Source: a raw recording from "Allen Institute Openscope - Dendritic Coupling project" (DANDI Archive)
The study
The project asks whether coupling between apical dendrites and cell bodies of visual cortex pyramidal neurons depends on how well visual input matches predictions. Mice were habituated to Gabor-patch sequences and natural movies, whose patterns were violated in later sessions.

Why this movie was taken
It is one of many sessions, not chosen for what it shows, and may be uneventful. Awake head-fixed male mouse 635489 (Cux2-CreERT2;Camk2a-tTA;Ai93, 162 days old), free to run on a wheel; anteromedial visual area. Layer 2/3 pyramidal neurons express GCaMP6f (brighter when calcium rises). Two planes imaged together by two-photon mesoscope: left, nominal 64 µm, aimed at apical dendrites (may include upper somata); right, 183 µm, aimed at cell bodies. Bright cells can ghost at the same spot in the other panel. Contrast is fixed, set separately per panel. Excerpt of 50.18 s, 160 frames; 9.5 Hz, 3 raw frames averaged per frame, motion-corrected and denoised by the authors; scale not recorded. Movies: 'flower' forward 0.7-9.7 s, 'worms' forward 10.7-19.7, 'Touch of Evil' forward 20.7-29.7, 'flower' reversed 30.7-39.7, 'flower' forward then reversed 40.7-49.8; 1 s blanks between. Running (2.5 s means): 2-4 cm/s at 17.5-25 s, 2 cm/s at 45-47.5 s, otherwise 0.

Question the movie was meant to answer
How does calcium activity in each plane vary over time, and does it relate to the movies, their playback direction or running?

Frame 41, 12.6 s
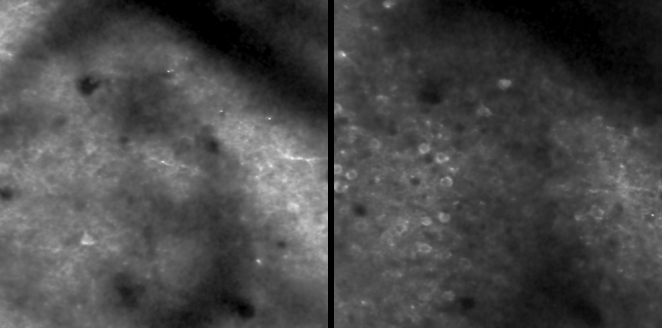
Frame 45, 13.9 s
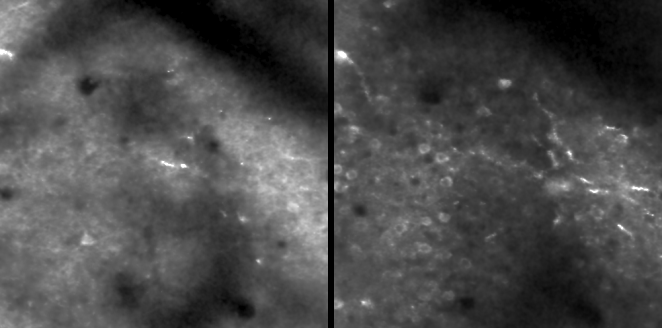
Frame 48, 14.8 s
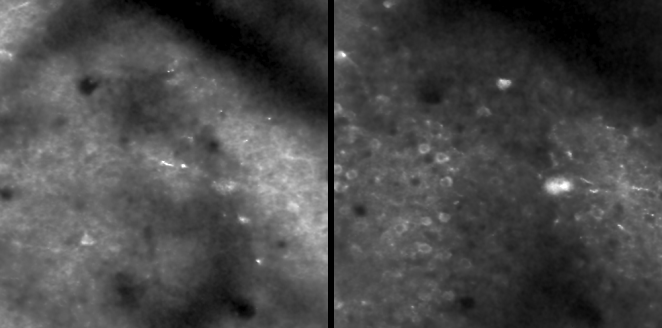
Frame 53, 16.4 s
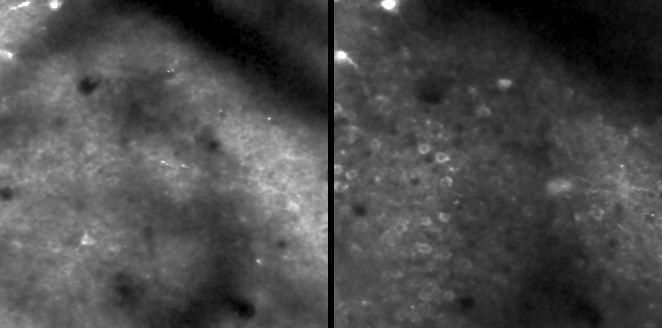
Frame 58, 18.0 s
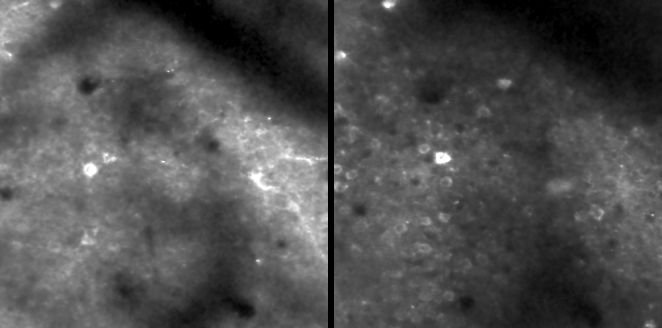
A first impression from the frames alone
Arbor dendrites become faintly visible one to several seconds before each joint rise. Seen: a curved beaded line and horizontal processes are faintly lit at 11.4-12.6 s, before the burst at 13.6-13.9 s. Segments that later saturate are faintly lit at 21.5-21.8 s, before 22.4 s. From 46.4 to 48.9 s, segments of the same arbor creep up before the rise at 50.2 s. The soma shows no matching build-up. Inference: a slow dendritic ramp (accumulating synaptic drive or weak spiking better seen in thin processes) may precede bursts and make them predictable. The serious alternative is a slow depth shift that brings these dendrites into focus, because nearby somata change outline over the same seconds.

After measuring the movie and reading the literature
Early dendrite glow is probably a denoising echo
The faint glow seen in a neuron's branches about three seconds before two of its bursts is most likely not a biological build-up: it starts about 10 displayed frames before each burst and ends about 10 frames after it, and 438 of 488 isolated bright events in six recordings show a similar early step, as expected if the noise-removal software borrows light from neighbouring frames.

The test that would settle this, looking at the same frames before denoising, could not be run. What follows is inference from timing.

A neuron whose dendrites brighten seconds before it bursts would suggest that drive builds up in the arbor and makes the burst predictable. The faint brightening is in the pixels, but its time course argues against biology. Before burst 1 the dendrites step up at frames 35-37 (10.7-11.4 s), stay almost flat and burst at frames 44-48. Afterwards they hold a similar faint level and fall at frames 56-59. Burst 2 has the same edges, at frames 63-64 and 84-85. In both of the two complete bursts the edges lie about ten displayed frames, 3.15 s or 30 raw frames, away. A symmetric window of that half-width explains 89% of the dendrite variance outside the bursts, and 46% or 40% at five or fifteen frames.

Unrelated structures share this. Of 488 isolated bright events in six movies from four mice, 438 have an early step (269 of 290 after merging simultaneous events), and in 268 the largest early rise falls 9 to 11 frames ahead, against 81 expected by chance. At random times 46% are positive. Background noise stays correlated for about 20 frames in all six movies.

The simplest account is that the denoiser builds each frame from about 30 earlier and 30 later frames, so a burst leaks backwards in time. The record says the movies were denoised, not how. Published work describes denoisers of this kind and their bias for fast signals.

Several measurements fit less well. Fifty events lack the step. Early and late steps correlate only 0.40 across events, and the step barely follows event size. Segment by segment the early rise does not scale with burst size, and the soma fit is poor. The leak would therefore have to be non-linear, which is untested. Smooth background components fit up to 68% of the quiet dendrite trace; I read these as denoiser noise, but without a z-stack depth was not measured. The first step also coincides with a visual movie's onset.

Part of the reader's description survives: the second rise at frames 68-70 before burst 2 exceeds the window model by up to 0.007. The soma rises then too, contrary to the claim of no somatic build-up. It is one burst, and could be weak activity. The creep at 46-50 s contains a separate small event and runs off the end of the clip, so it cannot be judged.

In these six excerpts, faint signal within about 3 s of a bright event is unsafe for ordering dendrites and somata in time.

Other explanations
Slow dendritic ramp or weak spiking as the main cause of the 3-s plateau: about 3%. Against: the step shape, the shared lead of about 10 frames in unrelated structures, the mirrored tail. For the last second only it stays open: residuals reach +0.007 at frames 69-71 and the pooled trace rises from 0.074 to 0.111 between -5 and -2 frames; part of the latter may be event onset. The soma rises at frames 66-70 too, so this would not be dendrite-specific.
Slow depth shift: about 2%. No z-stack, so depth was not measured. Five smooth background components explain 44-45% of the quiet dendrite trace and eight explain 65-68%, which on its face favours this rival; but they are sinusoid-like, as the denoiser's own noise correlation would give, so they cannot decide it. A depth shift would not be expected to lock to each structure's own event.
Visual response to 'worms' onset or to running: about 2%. The step at frame 35 does coincide with onset (10.7 s), and the drop near 17.5 s with running. With two bursts in one arbor this cannot be excluded alone; events at 231 distinct movie-onset times share the early step.
In-plane motion: at most 0.1 px.
Episode 3: the small event at frame 149 plus possible leak from a later burst; cannot tell.

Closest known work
Nearest opened: PMC10555843 (SUPPORT; passages). It says DeepCAD-RT and DeepInterpolation predict the current frame from past and future frames and give biased output when signals change fast relative to the frame rate. Same mechanism class; the passages do not describe a faint pre-event step or this dataset. What is left beyond it is only the measured size and timing of the echo in these six excerpts.
PMC9440141 (opened, passages): windows of DeepInterpolation and DeepCAD about 70-300 frames; no precursor in the passages.
PMC12552699 (FAST; opened, passages): warns of over-smoothing and artefacts; no pre-event leak in the passages.
PMC9931589 (DeepCAD-RT; opened, passages): mentions a DeepInterpolation model pretrained on the Ai93 reporter line, the reporter used here; no precursor in the passages.
PMC12121936 (opened, passages): only suggests such denoising for subcellular data.
PMC8833814 (DeepInterpolation): not open; its 30+30 window is my recollection, unverified.
PMC6974354 (layer 5 soma-dendrite coupling): abstract only.

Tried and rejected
Background components as a depth regressor: not usable, because they carry slow correlation that fits any slow trace. Per-segment scaling of pre-rise with burst size: r -0.01, not in favour of a simple proportional leak; one of 25 segments was a mis-assigned bright cell. Box-window fit on the soma: R2 at most 0.18, dominated by slow decay. First event average could count the same event in neighbouring tiles; repeated with connected patches and a random-time null, then per event and collapsed by onset.
Data handling: averaging 3 raw frames can smear by about one displayed frame, not ten; fixed contrast and gamma cannot move light in time; the excerpt's end truncates episode 3; the authors' denoising, before our excerpt, is the one processing step that could create the effect.

